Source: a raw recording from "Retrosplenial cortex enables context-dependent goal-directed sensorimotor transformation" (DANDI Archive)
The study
Thirsty head-fixed mice lick for water within 1 s of a 3 ms whisker deflection, rewarded only in one of two background noises; licking after a 10 ms tone is always rewarded. The authors ask how context changes cortical activity between sensation and movement.

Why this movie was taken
One of many recordings in calcium-indicator or control mice; not chosen for its content, so it may be uneventful. Awake left dorsal cortex, widefield through cleared skull; no single cells. GCaMP6f in layer 2/3 excitatory neurons (line inferred): brighter means more population calcium, but blood volume also alters brightness. One dF/F panel, -2.3% (black) to +4.8% (white), relative to each pixel's 25th percentile; no haemodynamic, motion or bleaching correction. Anterior right, lateral up, midline along bottom; top right corner is outside the brain and may flicker. 200 frames, 0.15 s apart (15 raw frames averaged), 0-29.85 s; 27.8 µm pixels, enlarged 2x. Pink noise (whisker rewarded). Whisker 2.9 s (lick ~3.2, water); tone 9.5 s (lick ~9.7, water); tone 17.4 s (no lick); whisker 28.5 s (lick ~28.7, water). Other movements unlisted. Approximate atlas positions (x,y %): whisker S1 (36,42), S2 (34,26), auditory (26,18), tongue/jaw S1 (61,41), tongue/jaw M1 (74,52), anterolateral motor (80,66), whisker M1/M2 (70,81), retrosplenial (43,90).

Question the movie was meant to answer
Does cortical brightness change around whisker deflections, tones and licks, where and when, and does it differ between trials?

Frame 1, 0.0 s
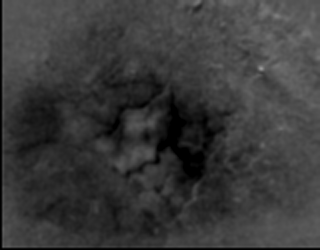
This is the left dorsal cortex of an awake, thirsty mouse, where layer 2/3 excitatory neurons carry GCaMP6f. When many of them fire, calcium enters and fluorescence rises, so each pixel reports the pooled activity of cell bodies and neuropil. Blood in the overlying vessels absorbs light and can mimic a fall. In other work, a whisker deflection excites whisker S1 and S2 through the thalamus within tens of milliseconds, and activity then spreads to whisker motor cortex; tones drive auditory cortex, and licking engages tongue and jaw areas. The experiment asks how background noise gates the path from touch to lick. Here pink noise makes the whisker rewarded, and at 0.15 s per frame the fast order within a response will be mostly blurred.

Now, nearly 3 s before the first deflection, most of the cortex lies below its own baseline: by 1–1.5% in whisker S1, tongue/jaw S1, visual, retrosplenial and whisker motor cortex, and by about 2% in probable forelimb cortex, with frontal areas least affected. The deepest zone has sharp, branching edges that follow vessels, so dilated vessels and blood-filled tissue probably explain much of the loss, although reduced neuronal calcium could contribute. The uneven patches between whisker S1 and the tongue/jaw area are tissue left between dark branches.

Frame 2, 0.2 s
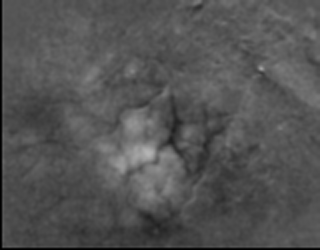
Fluorescence rises over nearly the whole cortex within one frame, without any listed stimulus. The gain is largest in probable limb and trunk S1, medial and anterior to whisker S1, at about 2%, but whisker S1 and tongue/jaw S1 gain more than 1%, auditory and visual cortex about 1%, and whisker motor cortex about 0.6%. Layer 2/3 neurons have probably become more active together, strongest where limb or postural movement would be represented; a spontaneous swing to a more active state, or arousal, would look the same.

Blood leaving the tissue could also produce part of this rise. In a calcium-insensitive GFP control mouse of the same dataset, tissue between dark vessels brightens by about 2% in 0.3 s while the arteries themselves clear more slowly. Here, too, the dark branches dividing the active patch persist as the tissue recovers, which fits vessels still full of blood. The speed alone therefore does not show that the earlier depression was neuronal. Brain motion could still sharpen these edges.

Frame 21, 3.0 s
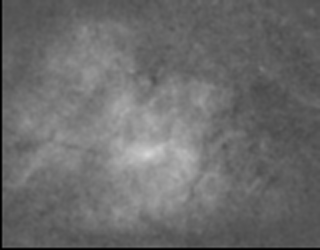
Layer 2/3 neurons in posterior and central cortex have just become more active together, about 0.1 s after the whisker deflection and before the first lick at about 3.2 s. Calcium fluorescence rises by 0.7–0.9% in one frame in whisker S1, S2 and visual cortex, but the peak lies medial and anterior to whisker S1, probably in limb and trunk S1. Whisker M1/M2 brightens only weakly, and anterolateral motor cortex stays low.

The timing fits a touch response, but whisker S1 was already climbing from about 2.5 s, before the deflection, and no focal whisker peak stands out. In other mice a deflection gives two focal responses, in whisker S1 and S2, that a calcium-insensitive control lacks [PMC8285666]. A postural or limb movement starting with the lick may contribute. So may blood: in this dataset's GFP control the whole field brightens by a similar amount around its first deflection and lick.

Spontaneous activity is a further alternative. Without a listed stimulus, an earlier broad rise was posterior at 0.3 s and more lateral by 0.9 s, then collapsed by about 1.4 s; smaller patches followed, including one near tongue/jaw S1 at 2.6 s. The vessel-shaped dark branches faded over a second or so, as expected if blood volume was settling.

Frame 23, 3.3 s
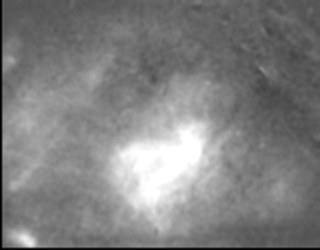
Limb and trunk sensorimotor cortex now dominates, probably because the mouse shifts its paws or posture as it licks. Its layer 2/3 calcium grows over two frames, with one lobe extending toward the medial side of tongue/jaw S1 and another toward the midline, until the centre exceeds the display limit of +4.8%. Limb feedback and local motor activity could both feed this rise.

Whisker S1 instead falls by 3.3 s, while S2 barely changes. That fits a brief touch response outlasted by movement-related activity, although a fading spontaneous wave remains possible. Tongue/jaw S1 rises to about 2.2% at 3.1 s and then holds. A faint frontal patch appears between anterolateral motor cortex and whisker M1/M2, so motor cortex is recruited only weakly here.

Sharp streaks at the edges suggest the brain shifted from 3.1 s, consistent with body movement around lick onset. Not all of the rise need be calcium: in a GFP control mouse of this dataset, limb cortex gains about 2% around its lick. There, however, the gain is greatest toward the midline and whisker motor cortex, whereas here it is focused on limb cortex and exceeds 4.8%, so neuronal activity probably supplies most of it.

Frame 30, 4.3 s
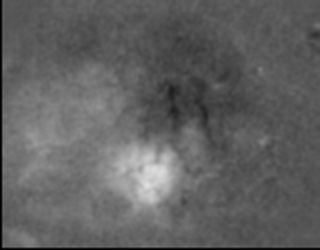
The limb and trunk response is narrowing to its posterior-medial part, suggesting that different body regions drive its two lobes. Calcium in the anterior lobe, probably forelimb cortex, falls by 3.6 s. The medial lobe, perhaps hindlimb and trunk, dims at 3.6 s, surges again to the display limit at 3.8–3.9 s, then declines. GCaMP6f decays within a few hundred milliseconds, so this second peak needs renewed firing, perhaps from another postural adjustment during drinking. The weak frontal activity also fades.

Whisker S1 remains about 1% above baseline at 4.3 s, so its fade was incomplete; continued whisking or arousal could sustain it after the brief touch. S2 has nearly settled.

From 4.2 s, cortex around and lateral to tongue/jaw S1 falls below its surroundings, along the branching vessels. More blood is the likeliest cause: in a GFP control mouse the same region starts to darken along its lateral arteries 0.5–0.9 s after a lick, with no calcium signal involved. The fall is somewhat faster here than in that mouse, so reduced firing may add to it. The motion streaks weaken together with this, suggesting the brain is settling back, which could sharpen the vessel edges.

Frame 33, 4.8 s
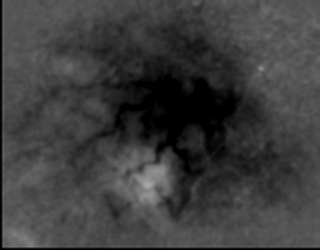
Blood is probably now flooding the cortex that was active around the lick: neurovascular coupling relaxes arterial muscle, and the extra haemoglobin absorbs light and hides calcium fluorescence. Lateral trunks near tongue/jaw S1 darken first, and by 4.5 s branches appear toward whisker S1 and the limb patch. They widen by 4.7 s; by 4.8 s the tissue between them also falls below the -2.3% display limit. The tree enters from the lateral side, as middle cerebral artery branches do, and the delay, about 1.6 s after the lick, fits functional hyperaemia. A GFP control mouse of this dataset shows the same sequence of dark lateral tree and dimming tissue after its lick, so no fall in neuronal calcium is needed. Lower calcium may still add to the loss.

The depression that opened the movie had the same shape and was probably mostly vascular too.

A small part of probable forelimb cortex resists the loss at 4.5 s, gaining only about 0.3% while its surroundings darken, so firing there may have continued briefly. The hindlimb/trunk patch remains bright but fades by 4.8 s, and whisker S1 and S2 fade too; decaying calcium and added blood cannot be separated here.

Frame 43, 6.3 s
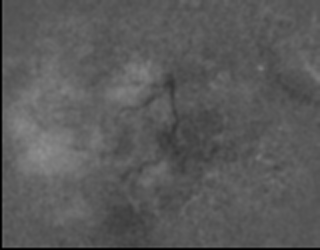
Functional hyperaemia probably peaks and then drains over this interval. From 4.8 to 5.3 s the loss spreads from the lateral vessels across tongue/jaw and forelimb cortex toward the midline, and the hindlimb/trunk patch collapses between 4.8 and 5.1 s as its calcium probably decays under the added blood. The tissue loss is deepest about 2 s after the lick; in a GFP control mouse of this dataset the lateral tree is darkest about 1.7 s after its first lick, so the delay fits arterial dilation.

Recovery starts by 5.6 s and much of the surrounding tissue clears by 5.8 s, although forelimb cortex lags until about 6.2 s. The arterial-looking branches fade more slowly and remain faint at 6.3 s. The GFP control's tissue also recovers by about 2% within 0.3 s while its arteries lag, so this fast clearing needs no rebound in layer 2/3 calcium.

By 6.3 s neurons in posterior cortex, probably visual areas, and a smaller patch beside anterior whisker S1/S2 become mildly active, and the posterior activity is gone a frame later. With no listed stimulus, this is probably spontaneous or due to unlisted whisking.

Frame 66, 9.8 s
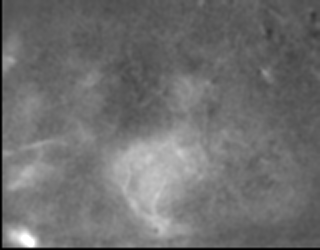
Limb and trunk sensorimotor cortex is strongly active again, about 0.3 s after the tone and 0.1 s after the lick. Its layer 2/3 calcium is higher than at 9.2 s, before the tone, while whisker S1 is relatively dim. Whisker S1 gained about 0.8% in the frame after the deflection but lost 0.1% after this tone; this contrast favours a touch contribution then and suggests that the shared limb response reflects movement around licking. Tongue/jaw S1 brightens modestly, but auditory cortex does not stand out.

From 9.6 s, vessels running toward the midline and a posterior-medial spot also shine. They are bright along their centres, and a GFP control mouse shows similar bright medial vessels and corner at its licks, so these are probably veins holding less blood. Large draining veins lose haemoglobin at locomotion onset in other mice [PMC11931294]. Streaks show that the brain also moved.

Licking is not the only drive. Without a listed event, activity ringed posterior cortex at 6.9 s, peaked in central limb cortex at about 7.7 s, extended medially by 8.1 s and faded by 9.2 s. Probable visual cortex then dipped and had largely recovered by 9.8 s. Its soft outline suggests a brief pause in firing, but soft posterior dimming also occurs with GFP, so blood is not excluded.

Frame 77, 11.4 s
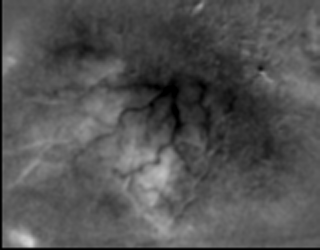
Limb and trunk cortex repeats the whisker-trial sequence after a tone-triggered lick, so touch is not needed for either its activation or the later loss. The response again narrows to its posterior-medial, probable hindlimb/trunk part and exceeds the display limit at 10.5 s, about 0.8 s after the lick. Firing must therefore have continued or resumed, perhaps through postural adjustment while drinking. Whisker S1 and posterior cortex also rise, by 1.5–2.5% above baseline, so their slow activity is not specific to touch. Probable forelimb cortex brightens briefly at 11.1 s.

Tissue around tongue/jaw S1 dims diffusely from 10.8 s. The same lateral vascular tree becomes visible at 11.1–11.3 s and darkens sharply by 11.4 s, about 1.7 s after the lick. The repeated delay, matched in a GFP control mouse, supports functional hyperaemia; the earlier diffuse loss could be blood in finer vessels or lower neuronal calcium. Auditory cortex shows no clear early tone response: a small patch nearby brightens only at 10.8 s, too late for a direct one, and the area then dims.

Vessels running to the midline stay bright until after the arterial tree begins to darken, as if veins held less blood while arteries filled. Strong streaks show that brain motion also sharpens edges.

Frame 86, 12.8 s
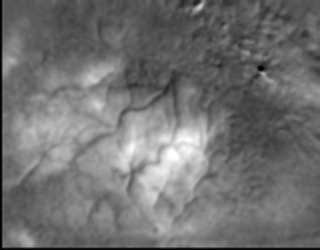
Added blood probably reaches its maximum at 11.7–11.8 s, about 2 s after the lick as in the whisker trial, then drains as the lateral trunks and their limb branches narrow by 12.3 s. This time the tissue between limb branches dims without collapsing, so layer 2/3 firing probably continued there or tissue blood rose less. A broad patch in posterior cortex, probably visual areas, flares abruptly at 11.6 s, gaining about 2% in one frame, holds to 11.7 s and fades by 12.3 s. With no listed stimulus, arousal or movement could drive it.

Limb and trunk cortex then reactivates without any listed event: calcium climbs through 12.6 s and exceeds the display limit in places by 12.8 s, this time most strongly in probable forelimb cortex. Whisker S1 and S2 rise more modestly, while tongue/jaw M1 stays low. Signs of brain displacement nearly vanish at 12.0–12.2 s and return with this rise, supporting an unlisted body movement. The vessels that run to the midline, which had turned dark, brighten again at the same step, as at the licks. Draining blood could also unmask some fluorescence.

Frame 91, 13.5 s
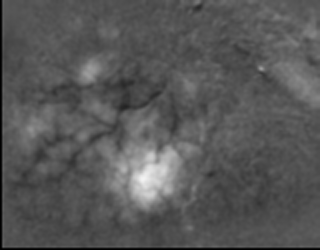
The unlisted episode narrows to posterior-medial limb cortex, probably hindlimb and trunk, just as after both rewarded licks, so this sequence may follow body movement in general rather than drinking alone. Probable forelimb cortex is still strong at 12.9 s but drops by 13.1 s, and whisker S1 and posterior cortex fade over the next frames. The brain-motion streaks largely vanish at the same step, suggesting that the movement ended or the brain settled back.

Hindlimb/trunk calcium dims to 13.3 s, then brightens slightly at 13.5 s while its surroundings keep darkening. Given GCaMP6f's decay, layer 2/3 neurons there probably kept firing or fired again, perhaps from a held posture or further limb movement. A small patch between S2 and auditory cortex also outlasts the broad fade, without a listed tone.

The lateral tree's branches toward whisker S1 have stayed dark since about 11.4 s. They lighten a little around 12.9 s and deepen again from 13.1–13.2 s. Dilation left from the lick is therefore the simplest explanation, with perhaps a small addition from this new activity.

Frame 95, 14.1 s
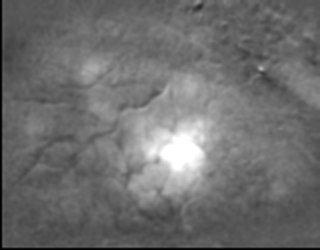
Layer 2/3 neurons in probable forelimb cortex fire together in a new, abrupt burst, with no listed stimulus or lick. Until 14.0 s the older hindlimb/trunk activity was dimming, as its calcium cleared, with a weak patch toward whisker S1 coming and going, and forelimb cortex had only begun to rise. Then within one frame a focus just anterior and lateral to it exceeds the display limit, while the hindlimb/trunk area itself stays moderate. This shift supports distinct body regions driving the two lobes, and a paw movement is the likeliest cause. Vessel rims sharpen and nearby cortex brightens modestly at the same step, consistent with body movement, though brain shift alone would hardly produce so compact a peak.

The small patch between S2 and auditory cortex persists throughout, so it does not follow this burst.

The lateral vascular tree has partly faded by 14.0 s but its branches toward whisker S1 still lie below the tissue beside them. That slow decline fits dilation left over from the lick better than fresh hyperaemia from the unlisted burst, although vessel edges altered by brain shift also contribute.

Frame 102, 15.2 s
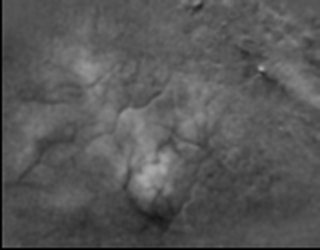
The forelimb burst ends quickly while activity passes to neighbouring and posterior areas, still with no listed event. Probable forelimb cortex stays saturated at its centre to about 14.5 s, as the hindlimb/trunk area brightens and a separate focus appears in posterior cortex, probably visual. By 14.7 s forelimb calcium is falling fast, and it is below 1% by 14.9 s. At 14.7 s an arc runs from the posterior focus toward auditory cortex and S2, and a band joins the medial side of whisker S1 to hindlimb/trunk cortex. A second, broader event, such as a posture change with arousal or a spontaneous wave, would fit, since the posterior focus arises apart from the forelimb one.

Both regions then fade, leaving hindlimb/trunk modestly raised at 15.2 s, the same late survivor as after both licks.

Vessels running to the midline, bright at the licks, are now dark from about 14.1 to 15.2 s, as if veins were carrying away the extra blood. Strong streaks and paired bright and dark rims along the lateral branches show brain shift as well, so the dark lines need not be new dilation driven by this burst. The patch between S2 and auditory cortex persists.

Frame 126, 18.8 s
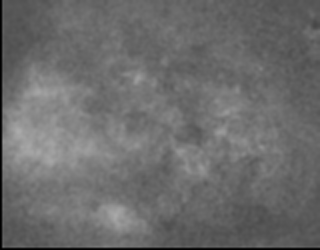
The mouse has probably become still, and cortex shifts from limb-dominated activity to slower, softer fluctuations typical of quiet wakefulness. By 15.6–15.8 s hindlimb/trunk calcium collapses, and the motion streaks and the remaining vessel contrast fade out by about 16 s, as the brain settles and blood returns to rest. Layer 2/3 activity rises near tongue/jaw S1 and spans toward anterior whisker S1/S2 by 16.4 s, while probable visual cortex dips about 1% below baseline. That dip is branchless and recovers by 16.8 s, which suggests a brief pause in firing, although soft posterior dimming nearly as large also occurs in a GFP control mouse.

The tone at 17.4 s meets this ongoing activity. Auditory cortex had already been raised since 16.8 s and holds the same level at 17.6 s, then drops by 17.7 s, so no tone response can be claimed. Without a lick, limb cortex shows no surge and the lateral vascular tree has not darkened by 18.8 s, strengthening the link between both signals and movement. Visual cortex brightens from 18.5 s and probable retrosplenial cortex by 18.8 s, perhaps spontaneously.

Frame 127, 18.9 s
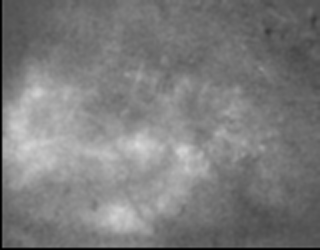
The quiet spell ends as layer 2/3 neurons become active across posterior, medial and limb cortex, about 1.5 s after the unanswered tone and with no listed event. Probable visual and retrosplenial areas were already raised at 18.8 s and now strengthen. Within this one frame, calcium also climbs in two foci, probably hindlimb/trunk and forelimb cortex, with a weaker band running from the forelimb focus toward the midline. Whisker S1 stays comparatively dim, and anterolateral and whisker motor cortex change little, although tongue/jaw M1 gains about 0.5%; the rise is broad but far from even.

Posterior cortex leading limb cortex resembles the unlisted episode at 6.9–7.7 s. A spontaneous wave, or arousal leading into a body movement, could produce this order. Signs of brain displacement are slight, so movement is less certain than in the earlier limb bursts. The delay and the lack of a secure auditory signal argue against a direct tone response. Less blood can lift fluorescence by 1–2% even with GFP, but the separate foci and the jump of up to 1.5% in one frame make rising calcium the likelier cause here.

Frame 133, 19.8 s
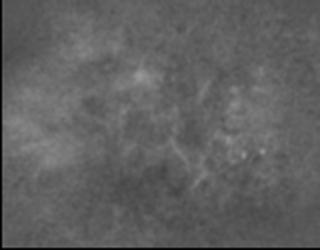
The broad active state breaks up region by region within about 0.9 s, which fits a spontaneous wave better than a single body movement. Probable retrosplenial calcium falls first, by 19.1 s, while the limb foci hold and a compact focus appears within posterior cortex, probably visual. The hindlimb/trunk focus drops by 19.2 s, at about the indicator's own decay rate, so firing there probably stopped abruptly. Probable forelimb cortex stays raised until about 19.7 s, then loses more than 1% in one frame, and posterior cortex fades more gradually.

Forelimb outlasting hindlimb reverses the order after both licks, so hindlimb/trunk cortex is not always the last survivor. A paw movement could sustain it, but strong motion streaks are absent. As these areas quieten, a small patch beside anterior whisker S1/S2, near the one at 6.3 s, strengthens to 19.6 s, perhaps from whisking or spontaneous firing.

By 19.8 s limb and medial cortex are low. The lateral vascular tree has not darkened, but the 2 s post-lick delay has not yet elapsed. Thin bright lines in forelimb cortex follow the arterial branches; without motion streaks they probably mark vessels holding less blood at rest, as a GFP control mouse also shows, rather than firing.

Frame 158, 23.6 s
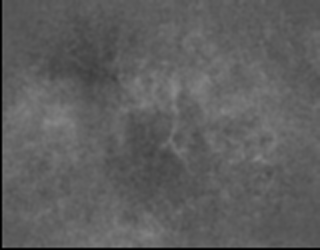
The cortex has settled into quiet-wakefulness fluctuations, with whisker, tongue/jaw and visual areas waxing and waning while hindlimb/trunk cortex stays low and no event is listed. At 20.3–20.4 s signal dips from tongue/jaw S1 to forelimb cortex, to about 0.6% below baseline. The outline is branchless and recovers by 21.0 s, as a brief pause in layer 2/3 firing would. But the delay of about 1.4 s suits hyperaemia, and the bright arterial lines lose their contrast at the same moment, so a modest refilling with blood fits at least as well.

Activity then rises broadly at 21.4–21.8 s, with foci in anterior whisker S1/S2 and near tongue/jaw cortex, ebbs by 22.4 s and returns at 22.9 s, now strongest in probable visual cortex. Spontaneous waves or whisking could produce this. By 23.6 s these areas fade and S2/auditory cortex dips.

No dark lateral tree forms around 21 s, so the 18.9 s activity evoked less arterial dilation than the licks did. Instead, a branch in limb cortex stays brighter than its surroundings from 21.0 s, without streaks. A GFP control mouse shows the same bright tree at rest, so this is probably narrowed arteries absorbing less light.

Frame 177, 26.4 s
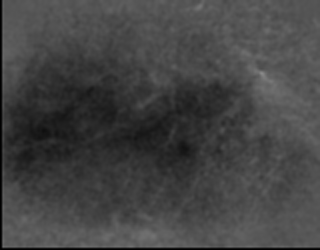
A brief spontaneous burst is followed by a broad loss of signal across posterior and central cortex, about 2 s before the next whisker deflection. Through 24.9 s only small patches come and go, in probable retrosplenial cortex at 24.0 s and visual cortex at 24.4 s. From 25.2 s calcium rises from forelimb cortex toward the midline and posterior cortex and peaks at 25.4 s; weak streaks near anterolateral motor cortex follow at 25.5 s, so a small body movement may accompany it.

Most of this is gone by 25.9 s. By 26.4 s a loss of about 1.3% below baseline runs from visual cortex past medial whisker S1 and limb cortex to tongue/jaw S1, sparing frontal cortex and the midline. A shared pause in layer 2/3 firing would fit its broad, branchless shape. Yet blood fits as well: it comes about 1 s after the burst, and the limb-cortex vessels, brighter than the tissue until 25.9 s, lose that contrast together with the tissue, as if refilling. In a GFP control mouse a branchless loss of similar depth occurs, with an equally small change in its arteries, so the two causes cannot be separated here.

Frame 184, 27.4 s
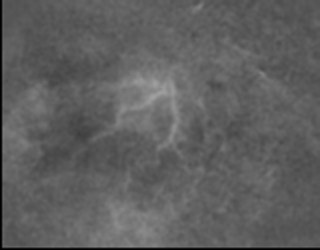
Posterior and central cortex is leaving its low state about 1 s before the next whisker deflection. The signal stays low to about 27.2 s and is deepest in probable visual cortex. Much of it lifts over the next two frames, starting strongest at anterior whisker S1/S2, which gains about 1.4% by 27.4 s. That patch had flickered up at 26.6 s and faded, so the first attempt was not sustained. By 27.4 s the far posterior edge and probable retrosplenial cortex also brighten modestly, while tissue between them stays low. With no listed event, a spontaneous return of layer 2/3 activity or whisking would both fit.

The lateral vascular tree appears as bright branches, the reverse of its darkening after licks. A GFP control mouse shows the same bright tree at rest, so its arteries are probably narrow, with less blood absorbing the fluorescence. The vessels had lost this contrast during the deepest loss, around 26.4 s, and began regaining it from 26.9 s, before most of the tissue recovered. That order fits a brief refilling that drained again, so blood probably contributed to the low state alongside any pause in firing.

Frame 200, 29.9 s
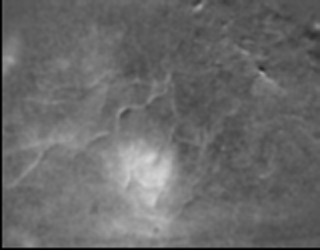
Layer 2/3 neurons again become active across much of posterior, medial and limb cortex around a touch-triggered lick, and activity then concentrates in probable hindlimb/trunk cortex. The recovery seen at 27.4 s had ebbed to near baseline by 28.2 s. At 28.7 s, about 0.2 s after the deflection and around the lick, calcium rises broadly. Whisker S1 gains about 0.7% in this frame, the same step as after the first deflection, but limb cortex gains 1.3% and no distinct whisker S1 peak appears, so touch, arousal and movement cannot be separated.

At 28.8 s probable forelimb cortex peaks near 3% and tongue/jaw S1 reaches about 2%. Both then fall, leaving hindlimb/trunk cortex standing out by 29.1 s as motion streaks return. It dips by 29.6 s and brightens again by 29.9 s, about 1.2 s after the lick, within a broader posterior rise. Late hindlimb/trunk activity follows all three rewarded licks, probably from posture or limb movement during drinking.

Meanwhile anterior whisker S1 and neighbouring tissue darken at 29.1–29.4 s, then partly recover. The branch there stays bright, so reduced firing or blood in finer vessels fits better than dilation of that artery. The trunk nearest tongue/jaw S1 loses its brightness from 29.0 s, perhaps starting to dilate, and vessels toward the midline brighten as at earlier licks, but the movie ends before the usual 2 s hyperaemia.

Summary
Layer 2/3 neurons in this awake cortex alternate between movement-linked bursts and spontaneous fluctuations, while blood volume follows some bursts. GFaMP-type signals pool calcium and blood: here GCaMP6f reports population calcium, which added blood can hide and lost blood can mimic. Around the licks at about 3.2, 9.7 and 28.7 s, activity rose broadly and then concentrated in probable hindlimb/trunk cortex (3.9, 10.5 and 29.9 s), probably through body movement during drinking. After the first two licks, a lateral vascular tree darkened, visibly by 4.3–4.5 and 11.1–11.4 s, and the loss was deepest about 2 s after the lick, as functional hyperaemia would predict. A GFP control mouse shows the same dark tree after its licks, so calcium is not needed to explain it. Vessels running to the midline brightened at the licks before the tree darkened, probably veins holding less blood.

Limb bursts also arose without listed events, at about 7.7, 12.8, 14.1 and 25.4 s. From about 15.8 s, as signs of brain motion vanished, posterior and whisker areas waxed and waned, with a broad wave at 18.9 s and a low-signal state from about 26.1 to 27.2 s. The last touch and lick then recruited limb cortex again.

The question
Partly. Brightness rises around all three rewarded licks, most strongly in limb and trunk cortex, from 3.0–3.9, 9.6–10.5 and 28.7–29.9 s. Tongue/jaw S1 also reaches about 2% in both whisker trials; frontal motor areas change less. The unanswered tone evokes no limb surge by 18.8 s, and auditory cortex shows no secure response to either tone. Whisker S1 gains 0.7–0.8% in the frame after both deflections and loses about 0.1% after both tones, which favours a touch contribution. But it was already climbing before the first deflection, limb cortex gains at least as much, and a GFP control mouse brightens by a similar amount around one deflection. The two whisker trials also differ in vascular state: the tree starts to darken within about 1 s of both licks, but from a brighter start in the second, and the movie ends first. With two trials per stimulus, 0.15 s frames, spontaneous waves and unlisted movements, touch, tone and movement cannot be separated. Pink noise alone cannot test context.

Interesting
1. Probable hindlimb/trunk cortex is active late after every rewarded lick and also persists after an unlisted burst (13.5 s). It may report posture rather than drinking or reward. Limb cortex brightens by about 2% in the GFP control too, but there the medial and whisker motor areas brighten more, so the limb focus here is probably calcium. Confidence: moderate for movement, low for body part. Test with limb video, paw sensors and somatotopic mapping, and reward delivered without licking.

2. The lateral tree darkens after two licks but not after the 18.9 s wave, and it appears bright at rest, as in the GFP control, while midline-draining vessels brighten first. Movement or arousal may dilate these arteries more than cortical firing alone, and veins may empty early, as at locomotion onset in other mice [PMC11931294]. Confidence: high for a vascular tree, moderate for narrowing at rest, low for venous emptying. Test with motion correction, reflectance imaging at haemoglobin-absorbing wavelengths and direct vessel diameters.

3. A broad, branchless loss of signal at 26.4 s ends about 1 s before the last deflection. It could be a shared pause in firing, but bright vessels lose their contrast with it and GFP shows similar branchless losses, so blood may explain much of it. Confidence: low. Test with electrode recordings and pupil tracking, sorting many whisker trials by pre-stimulus activity.

